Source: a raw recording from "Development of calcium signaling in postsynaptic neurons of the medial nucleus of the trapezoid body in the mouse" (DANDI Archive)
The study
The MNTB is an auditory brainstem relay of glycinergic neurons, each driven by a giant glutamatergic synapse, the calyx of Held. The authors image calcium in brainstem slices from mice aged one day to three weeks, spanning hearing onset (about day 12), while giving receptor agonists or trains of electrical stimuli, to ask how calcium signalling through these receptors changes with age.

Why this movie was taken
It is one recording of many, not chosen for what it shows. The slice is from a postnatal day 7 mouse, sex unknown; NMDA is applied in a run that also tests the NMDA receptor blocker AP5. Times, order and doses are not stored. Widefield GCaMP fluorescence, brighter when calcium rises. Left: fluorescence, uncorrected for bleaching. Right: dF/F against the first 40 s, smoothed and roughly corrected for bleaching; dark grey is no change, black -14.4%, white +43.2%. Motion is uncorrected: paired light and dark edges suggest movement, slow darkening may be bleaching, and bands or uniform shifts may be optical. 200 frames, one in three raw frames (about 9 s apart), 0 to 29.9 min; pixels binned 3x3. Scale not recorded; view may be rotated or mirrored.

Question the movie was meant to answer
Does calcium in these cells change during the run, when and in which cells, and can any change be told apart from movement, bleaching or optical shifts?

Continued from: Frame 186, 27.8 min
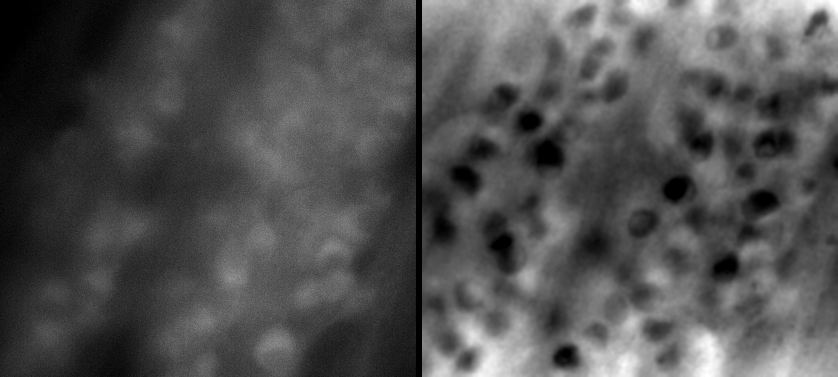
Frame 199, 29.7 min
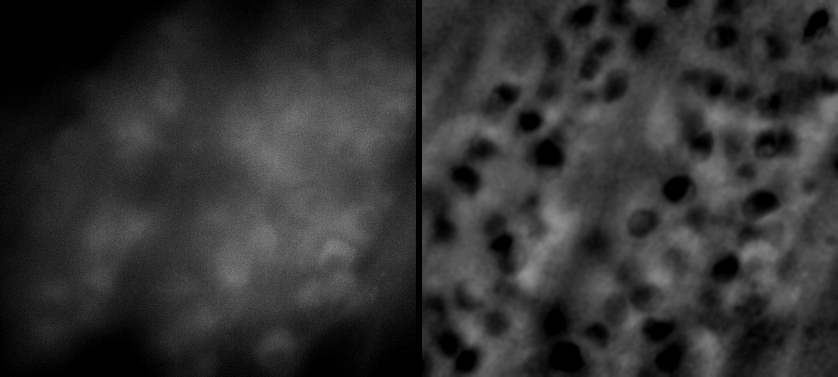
The neurons show no calcium response; the image of them continues to soften. From 27.8 to 29.7 min cell edges in the centre lose about a tenth of their remaining sharpness and central fluorescence falls by about 1%. The disc-like soma in the cluster beyond the cell-poor zone fades along with its surroundings, so calcium clearance cannot be claimed.

Somata, neuropil and cell-poor tissue at two opposite margins dim unevenly from 28.1 to 28.7 min, rebound at 28.8 to 28.9, darken at 29.1, brighten again for one frame at 29.2 and then stay low to 29.7. NMDA receptor block by AP5 should not reverse and return within a minute, nor dim tissue with few cells. At the margins, cells vanish at 29.7 min mainly because less light is recorded there; the gradual blur in the middle is separate and fits lasting loss of focus.

The round neuron's rim and the dark outlines remain marks of the baseline layout. The somatic and broader central rise in the first few minutes remains the best evidence of calcium entry; AP5's effect cannot be judged.

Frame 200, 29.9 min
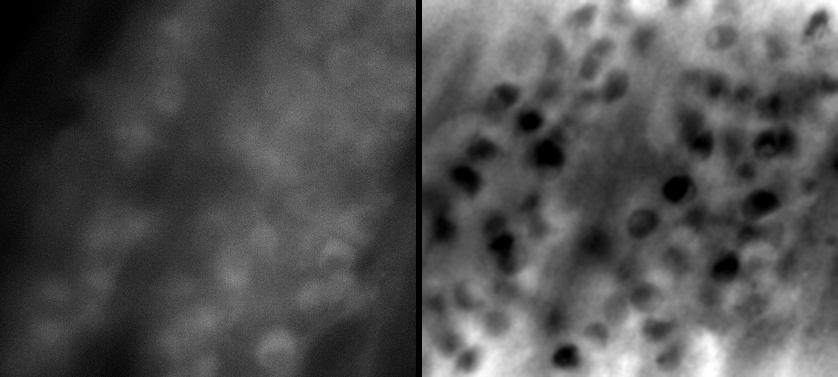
The neurons end the recording with no calcium change that follows individual cells. Within about 9 s, somata, neuropil and cell-poor tissue at two opposite margins brighten strongly together, and the gain fades to nothing toward the middle, which stays within about 0.2%. NMDA-driven entry should lift somata above their surroundings, but the sites of marginal somata remain darker than the tissue around them. Marginal cells become easier to see because more light is recorded there; cells in the middle are exactly as blurred as one frame earlier.

The strongly dark sites and the round neuron's outline closely match the negative of the baseline image. The original cells have drifted and left focus, so these marks show neither low calcium nor still tissue.

Over the whole run, calcium entry is well supported in scattered somata from about 0.6 min and in the population at 2.4 to 3.2 min. Without application times or a clear later response, AP5 block remains untested here.

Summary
MNTB principal neurons at P7 are normally driven by the calyx of Held. NMDA receptors on these cells admit calcium once depolarization relieves magnesium block. The neurons began near rest, with small rises in two somata during the baseline. Scattered somata brightened from about 0.6 min, nearly all joined at 2.4 to 2.7 min, and the rise peaked at 3.0 min. Half of the central rise was gone by about 4.5 min, and no second calcium wave followed. Clearance, desensitization, washout or AP5 could explain the fall.

The tissue drifted from the first minute, slid by about a sixth of a soma diameter between 2.9 and 4.3 min, and had moved by roughly half a soma by the end while steadily losing focus. Cells seen early blurred out and others became sharp. The late dF/F map is largely a negative of the baseline image, so its fixed dark somata show neither still tissue nor steady calcium. The margins flickered from the first frames to 29.9 min.

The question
Partly answered. Calcium rises in scattered somata from about 0.6 min and in the population at 2.4 to 3.2 min, on both sides of the cell-poor zone. Whole-soma brightening without a dark partner, and different onset times among neighbours, support this. The diffuse part of the rise is probably neuropil and out-of-focus cells: it fills the middle of the field, which the margin flicker leaves unchanged. Three other NMDA recordings of the dataset, one from the same mouse, start their shared rise near 2.5 to 2.7 min, which points to timed drug arrival.

Later changes cannot be assigned to calcium. Long-bright somata fade slowly, as clearance, bleaching or defocus would produce. A 1 to 2% brightening on one side of the nucleus at 18.4 to 20 min includes cell-poor tissue and is not soma-specific. The margin shifts, as between 26.7 and 26.9 min, reverse within one frame, are even along each margin and fade to nothing centrally, so they probably come from exposure or illumination timing. AP5 action cannot be judged.

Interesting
1. Some neurons rose nearly two minutes before the shared response, and two changed within the baseline. Since the shared rise comes at a similar time in other recordings, the earliest cells were probably active before NMDA arrived, through their own firing or calyx release. Moderate confidence. Test with a longer baseline and timed NMDA, with and without tetrodotoxin and glutamate receptor blockers.

2. The fastest tissue displacement coincided with the calcium peak and its first fall. Excitotoxic NMDA receptor activation is known to make neurons swell through ion and water entry [PMC3758302], but drift had begun earlier and perfusion could do the same. Displacement is well supported; swelling is speculative. Test by tracking a calcium-insensitive volume marker in three dimensions, with vehicle, NMDA and NMDA plus AP5.

3. The other run from this mouse shows a second population rise from about 16.4 min, roughly a fifth of the first, despite similar loss of focus; this run shows no equivalent. AP5 during a second NMDA application here would fit, as would no second application or a failing slice. Low confidence, because times and order are unknown. In rat pups, bath NMDA also acts on receptors in the calyx itself, and AP5 blocks that too [PMC5541344]. Test with logged applications, interleaving NMDA alone and NMDA plus AP5.

